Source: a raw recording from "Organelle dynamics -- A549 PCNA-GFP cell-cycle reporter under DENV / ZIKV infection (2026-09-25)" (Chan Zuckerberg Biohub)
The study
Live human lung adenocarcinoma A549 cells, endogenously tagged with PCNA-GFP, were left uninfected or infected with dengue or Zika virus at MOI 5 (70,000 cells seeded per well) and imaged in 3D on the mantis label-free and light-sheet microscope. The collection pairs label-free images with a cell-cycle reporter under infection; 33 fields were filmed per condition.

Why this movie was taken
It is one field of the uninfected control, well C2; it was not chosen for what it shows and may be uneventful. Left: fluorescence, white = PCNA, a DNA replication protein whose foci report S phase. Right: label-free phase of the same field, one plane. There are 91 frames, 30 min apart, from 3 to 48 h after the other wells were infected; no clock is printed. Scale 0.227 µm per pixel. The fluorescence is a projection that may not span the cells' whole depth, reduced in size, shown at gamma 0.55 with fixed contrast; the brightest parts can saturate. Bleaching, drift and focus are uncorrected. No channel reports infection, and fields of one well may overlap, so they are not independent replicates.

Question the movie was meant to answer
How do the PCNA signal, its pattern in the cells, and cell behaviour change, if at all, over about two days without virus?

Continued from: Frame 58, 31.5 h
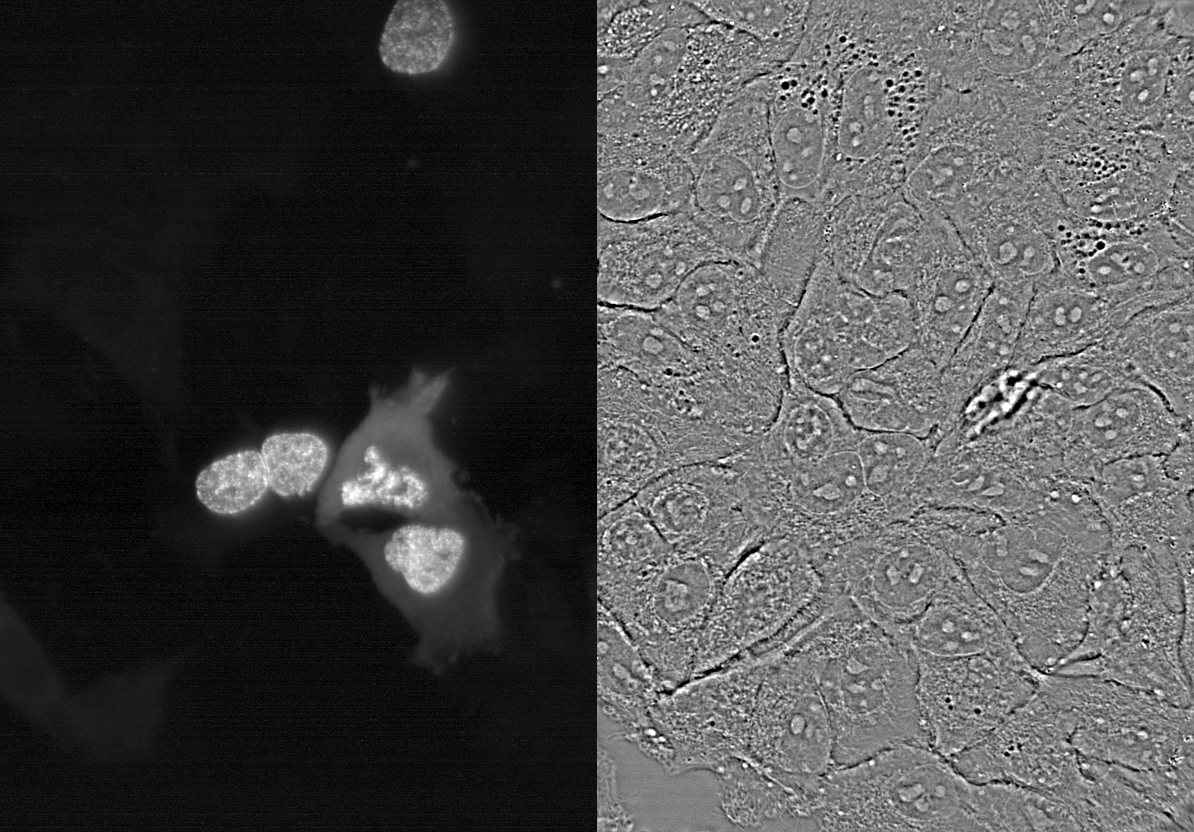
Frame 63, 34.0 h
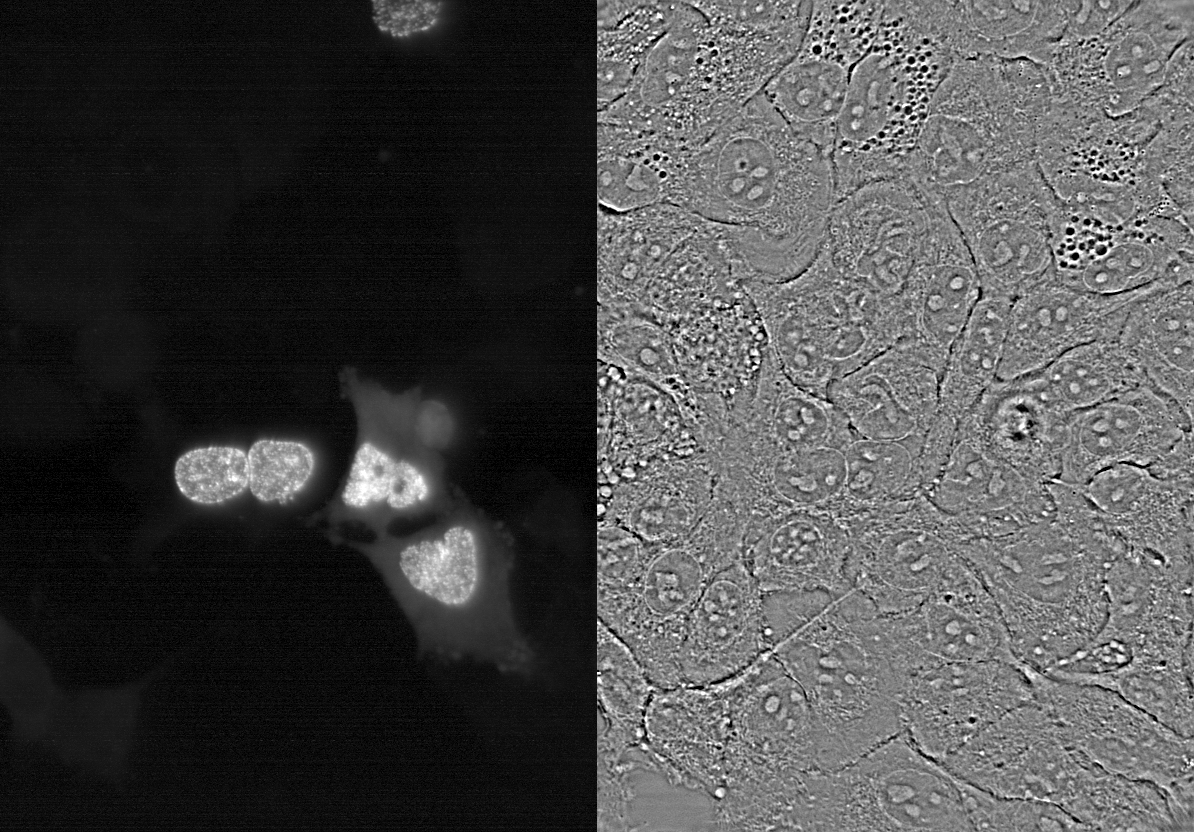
The nucleus that had dimmed now regains its PCNA, which favours a transient envelope leak that resealed, or restored import, over lasting damage. By 32 h its PCNA is about five times the cytoplasmic level, and the cytoplasm darkens as the nucleus refills. Its irregular clusters merge between 32 and 33.5 h into a bright, lobed nucleus with PCNA-poor nucleolar holes. Unfolding of the lobes could contribute, and saturation hides whether foci persist, so its S-phase stage is unclear. Its sister keeps many fine foci.

Both nuclei of the binucleate cell develop a PCNA rim together by 33 to 34 h, fitting forks reaching peripheral, late-replicating chromatin. Their programme remains synchronous, about 11 h after the first foci. Whether that is slower than in their mother is unknown, because she was already in S phase when filming began; the other founder cell was focal for at least 7 h before its own rim sharpened. The gap cell's foci look coarser as it leaves the field.

The refractile body rounds up, and a faint PCNA-positive sphere matches it beside the recovering daughter. That supports its being a dead, tagged remnant, perhaps being engulfed; autofluorescence remains possible.

Unlabelled cells round and bleb at the left edge and lower left; the lower-left one flattens, leaving two adjacent nuclei, probably daughters.

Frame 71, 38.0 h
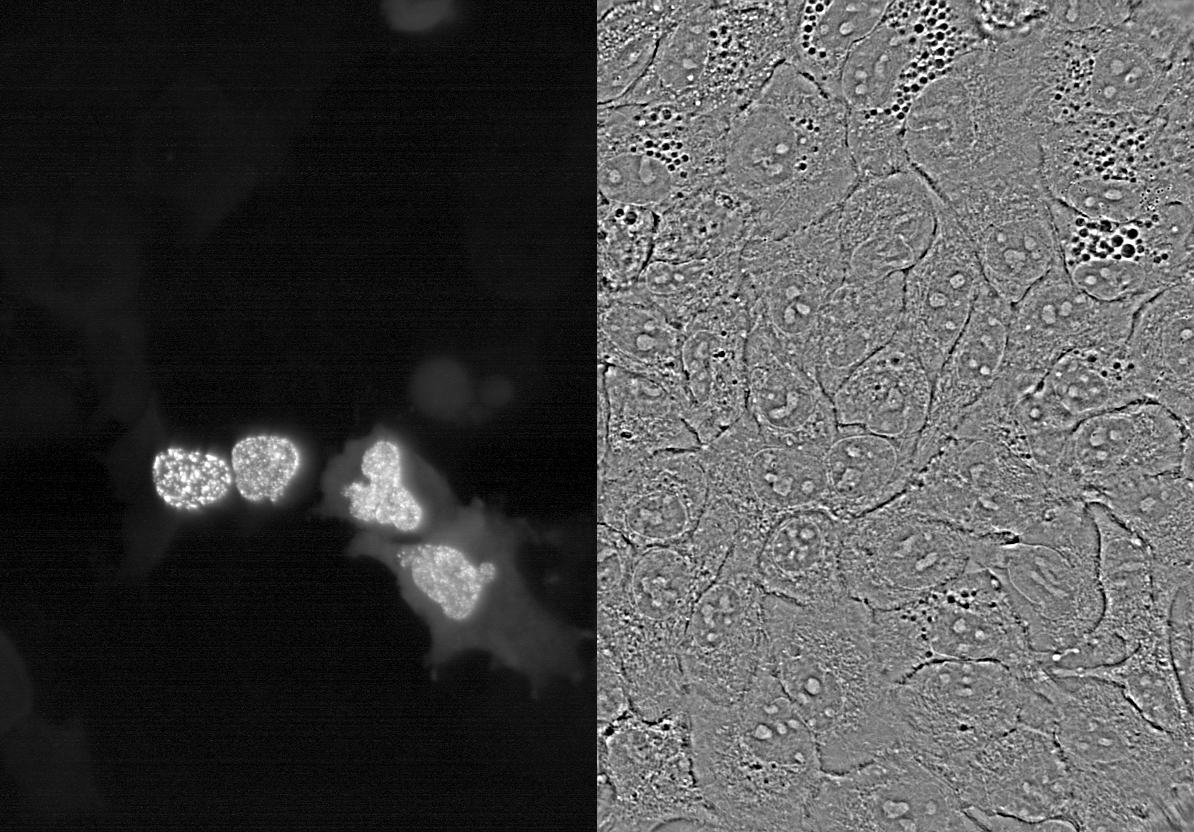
The two nuclei of the binucleate cell continue S phase but fall out of step. From 36.5 h the left nucleus gathers PCNA into fewer, larger foci, strikingly coarse by 38 h, as expected when replication reaches late heterochromatin. Its partner keeps a rim and finer foci. Shared cytoplasm may have aligned their entry, but local factors, perhaps unequal chromosome content after missegregation, probably set their later pace.

Both newer daughters still carry granular PCNA, so S phase probably continues. The formerly dimmed nucleus is fully refilled, with texture visible again. Its sister's nucleus pinches out a lobe at 35.5 to 36 h, then folds back, leaving a small bud; force on a deformable envelope could explain this. From 36.5 h small PCNA-bright particles also sit just beyond its opposite side, perhaps herniated chromatin or micronuclei carrying clamps.

The dead remnant breaks into two faint spheres and loses refractility, fitting digestion by a neighbour, though uptake is unproven. At the upper edge, a rounded cell with diffuse PCNA, possibly the returning gap cell, is probably in mitosis. An unlabelled cell rounds at 37.5 h and probably divides, while cells close the lower-left gap.

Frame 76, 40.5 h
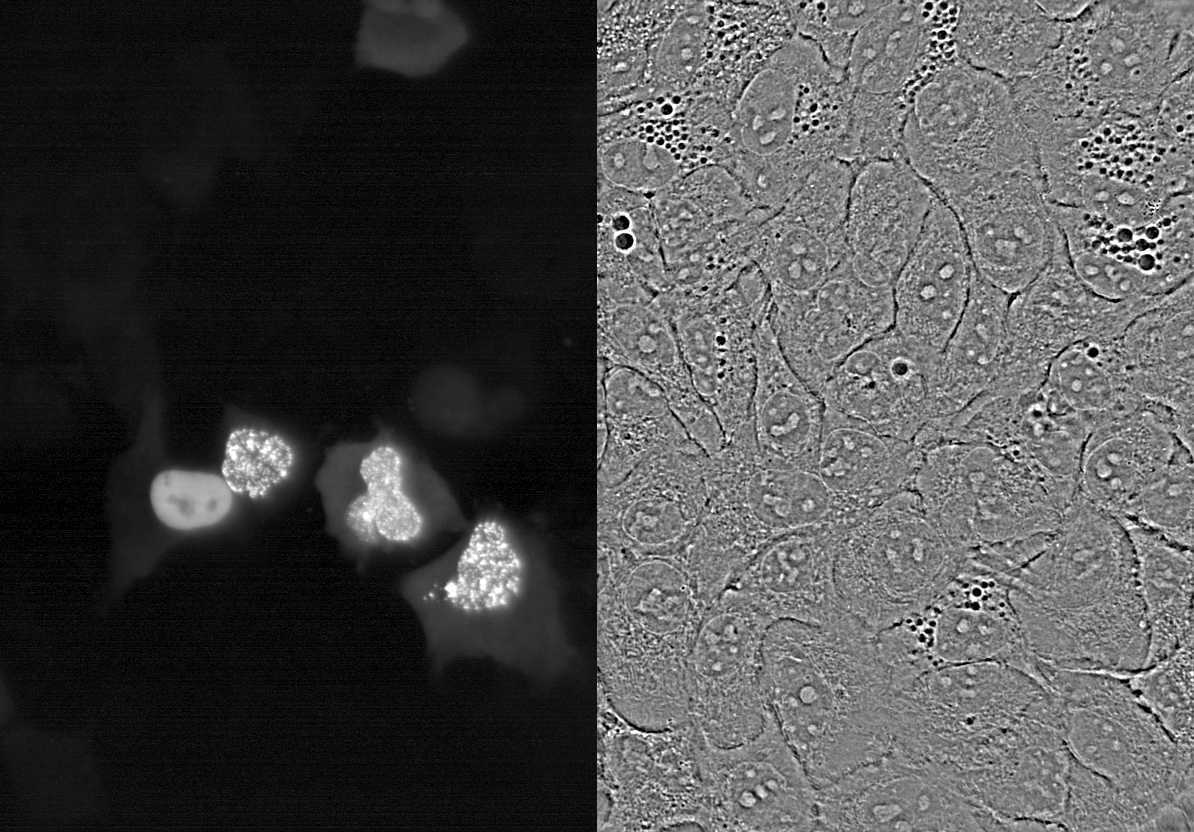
The left nucleus of the presumed binucleate cell finishes S phase while its partner is still replicating. Its coarse foci persist at 38.5 h, but by 39 h PCNA is diffuse with only a few remnants, and by 39.5 h it is uniform around dark nucleoli. Its last clamps have therefore unloaded, about 17 h after the first foci, and it is in G2. Its partner's foci coarsen, suggesting later S. In fused cells, a G2 nucleus typically waits for an S-phase one, so a shared cytoplasm remains possible, but this divergence also reopens the possibility of two separate, touching cells.

The lower newer daughter reabsorbs its nuclear bud by 38.5 h, and its foci then coarsen, probably as it nears late S. Its nucleus is drawn to a point on the side where PCNA particles lay earlier; they are hard to separate at 38.5 h, but from 39 h bright particles again extend beyond that tip. Herniated chromatin or micronuclei could explain them. Its sister keeps finer texture. The upper-edge cell spreads, and by 40.5 h PCNA-richer bodies show at the field's border, probably nuclei re-forming after mitosis, though most of the cell lies out of view.

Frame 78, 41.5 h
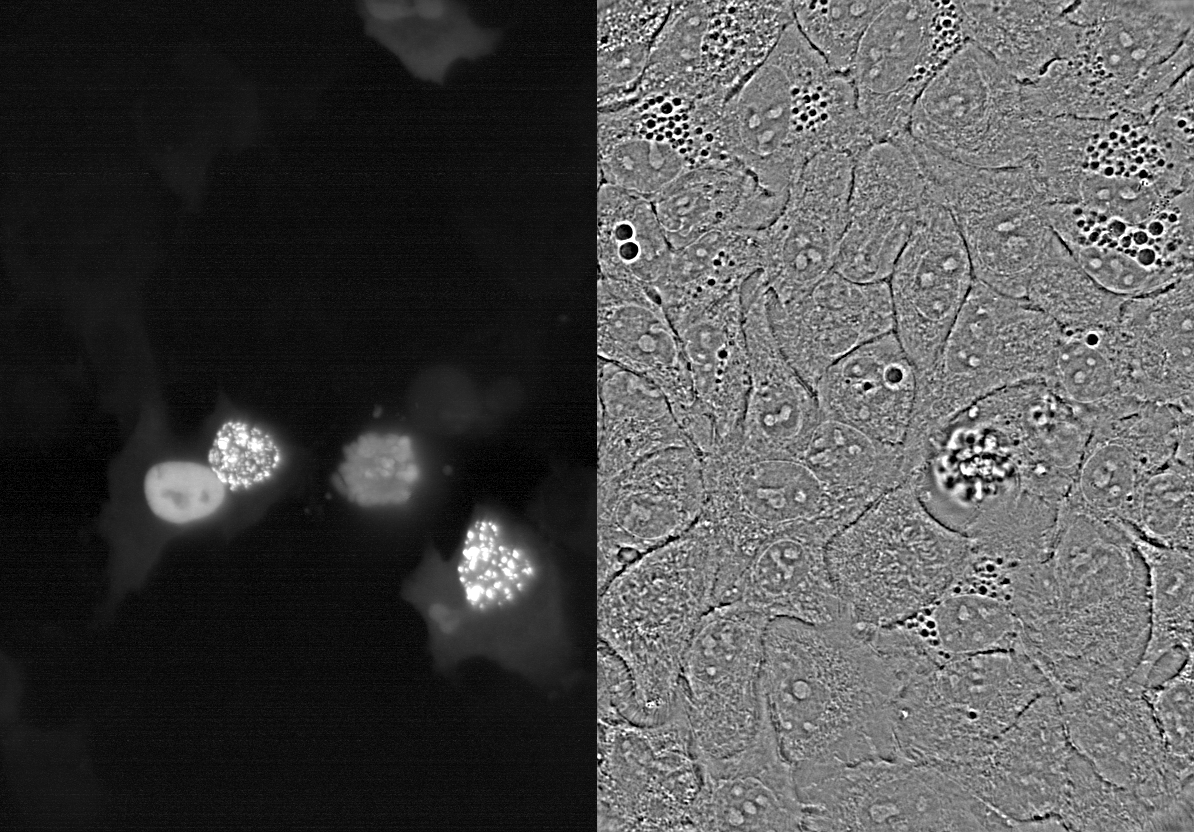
The formerly dimmed daughter dies abruptly, probably by apoptosis, apparently without leaving S phase. At 40.5 h its lobed nucleus still holds finely textured PCNA. By 41 h the nucleus has compacted and lost its foci, and the whole cell surface blebs, as strong actomyosin contraction would produce. By 41.5 h the cell has shrunk into a refractile cluster of blebs with PCNA spread through it, so the nuclear barrier has probably failed. Mitosis fits poorly, as no G2-like interval, metaphase plate or pair of daughters appears. Lasting damage behind the 28.5 to 30.5 h dimming is therefore plausible again, though PCNA refilling showed that import had recovered.

Its sister survives, its foci becoming fewer and larger as in later S. The particles at its nuclear tip disappear by 41 h; a dim PCNA-positive body beside the nucleus at 41.5 h could be a micronucleus or an engulfed fragment. The G2-like nucleus stays diffuse while its partner replicates, compatible with waiting in a shared cytoplasm.

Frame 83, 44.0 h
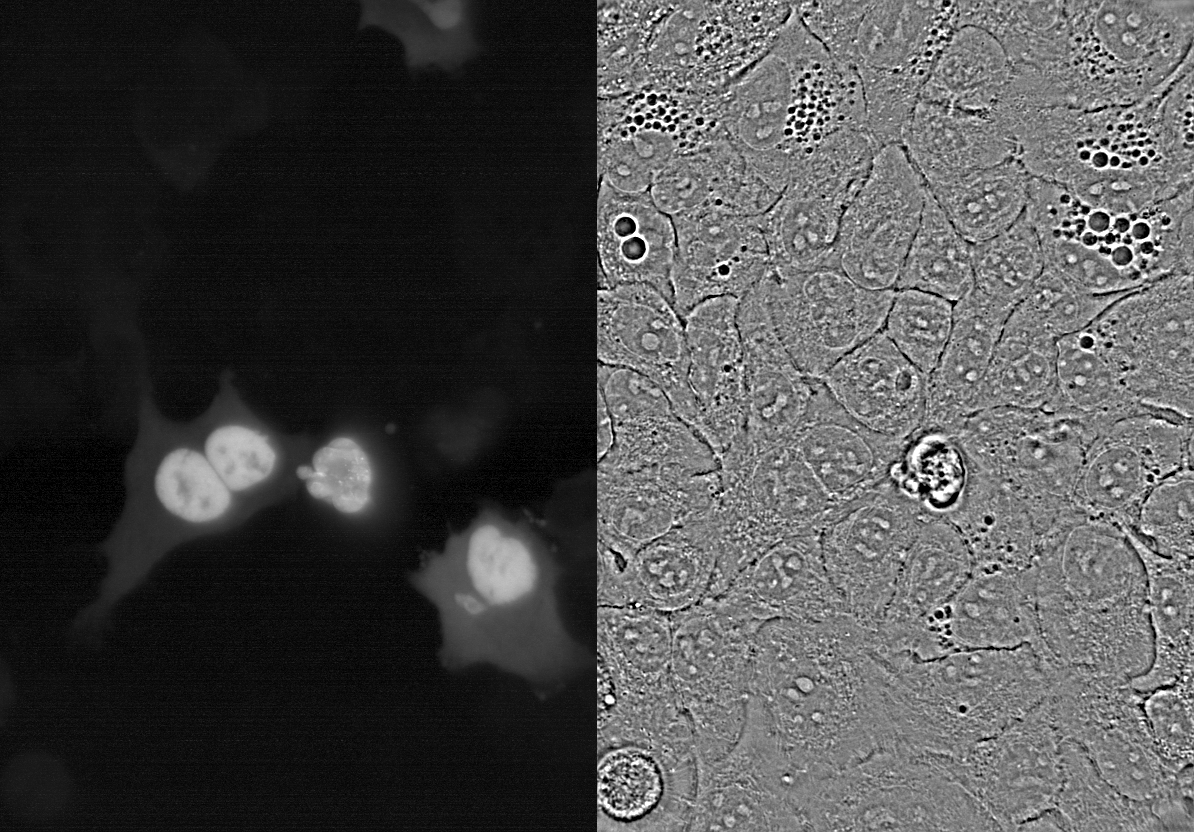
Both surviving tagged lineages complete DNA replication. In the lower daughter, most foci vanish between 41.5 and 42 h, leaving a few at the nuclear rim, and PCNA is diffuse by 42.5 h. Its clamps have unloaded after roughly 15 h of S phase. The binucleate cell's second nucleus follows: its foci thin at 43.5 h and disappear by 44 h, about 4.5 h after its partner. That partner has waited in apparent G2 longer than its mother did, which, with the continuous cytoplasm around both nuclei, strengthens the shared-cytoplasm reading.

The body beside the lower daughter's nucleus brightens as clamps become free and tapers toward the nucleus. This favours a nuclear bud or import-competent micronucleus over an engulfed fragment. By 44 h it dims and crumples, perhaps because its envelope ruptured.

The dying daughter contracts into a compact, refractile body with fewer, larger blebs, consistent with apoptosis. Unlabelled cells still divide in the crowded sheet: one rounds at the upper edge at 43 h and leaves adjacent cells, while another rounds at lower left.

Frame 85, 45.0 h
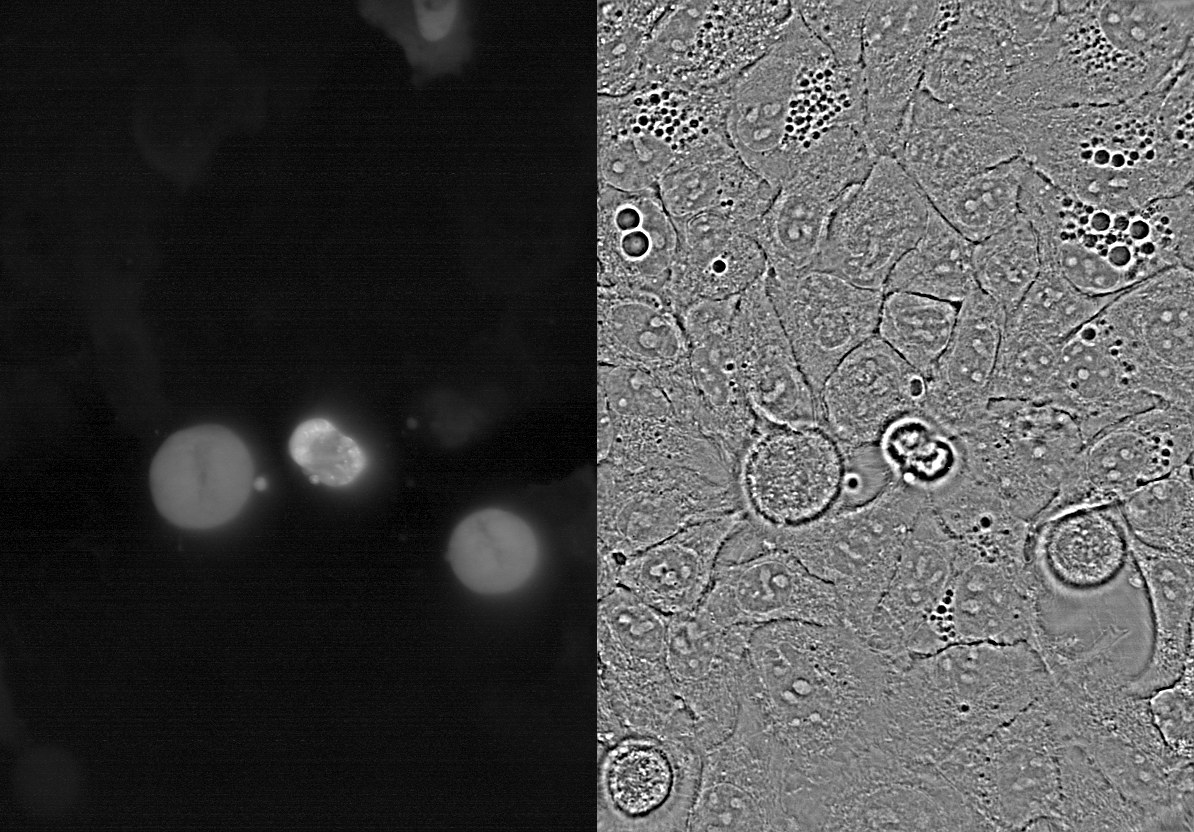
The binucleate cell enters mitosis with both nuclei together, which settles in favour of a shared cytoplasm over two touching cells. By 44.5 h PCNA fills it evenly, so both envelopes have broken down within 30 min, and by 45 h it is one large sphere with a single PCNA-poor bar, probably both chromosome sets on one metaphase plate. The leading nucleus had waited about 5 h in apparent G2, while its partner had an hour at most after losing its foci. A shared pool of mitotic kinase, held back until the slower nucleus finished replicating, would explain this.

The lower daughter follows: its margins retract raggedly at 44.5 h while PCNA is still nuclear, and by 45 h it is round with its own plate, after about 2.5 h of G2. The fate of its side body is now unreadable.

The apoptotic cell condenses into two lobes; a PCNA-positive bleb seems to detach from it and lies against the mitotic cell. The unlabelled round cell has not divided.

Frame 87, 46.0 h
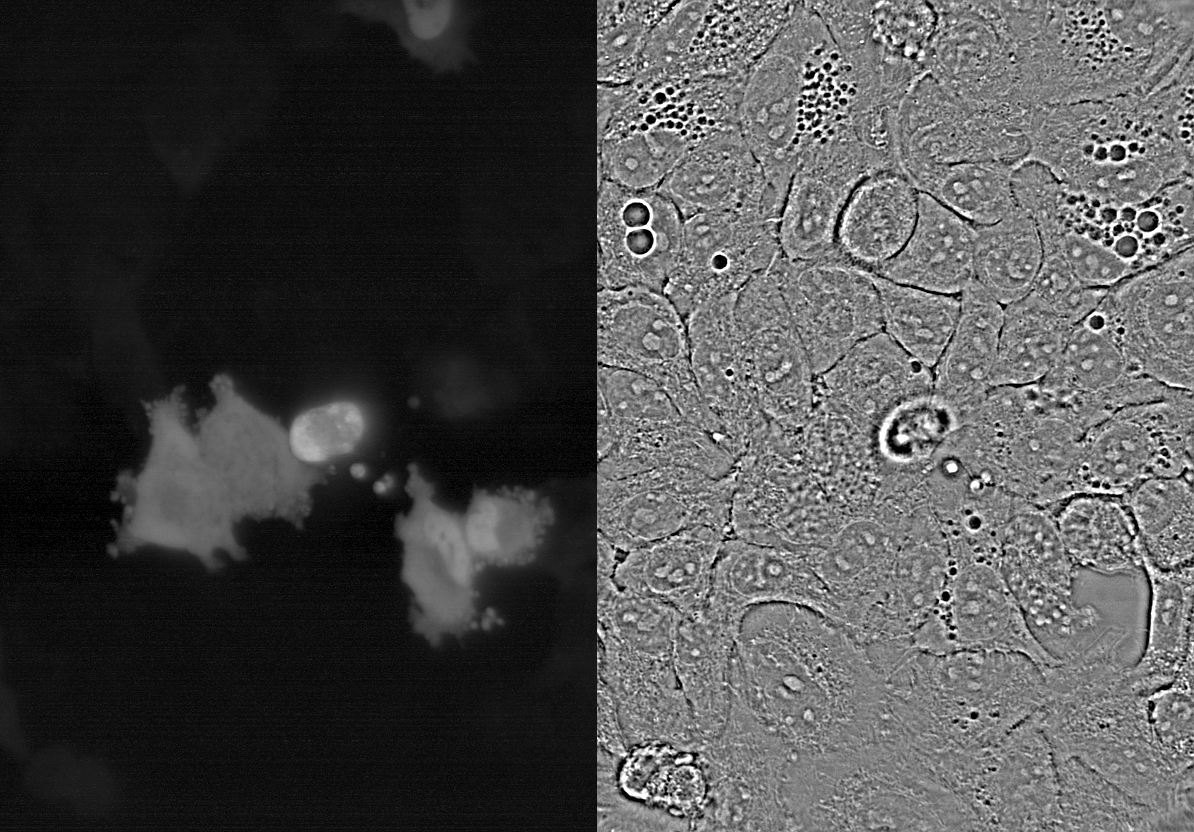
Both tagged mitotic cells pass from metaphase to cleavage within 30 min, but only one pair promptly rebuilds importing nuclei. At 45.5 h each is two blebbing bodies, so the binucleate cell's merged chromosome sets did not visibly delay anaphase. By 46 h the lower daughter's progeny each have one PCNA-enriched nucleus, one elongated with probable nucleolar holes, and no clear micronucleus. The binucleate cell's larger progeny spread broad, ragged margins, yet their PCNA remains cytoplasmic, with at most a faint, PCNA-poor oval in one. Slower envelope sealing or disordered segregation of the extra chromosomes could explain this, as could slightly later mitotic exit. Their shared boundary is faint, so abscission or even lasting separation is unproven.

The apoptotic cell stays compact and sheds small PCNA-positive bodies.

The long-rounded unlabelled cell at lower left becomes a lobed, blebbing pair by 46 h, probably cytokinesis, though death is possible. Another unlabelled cell rounds above the centre, suggesting mitotic entry.

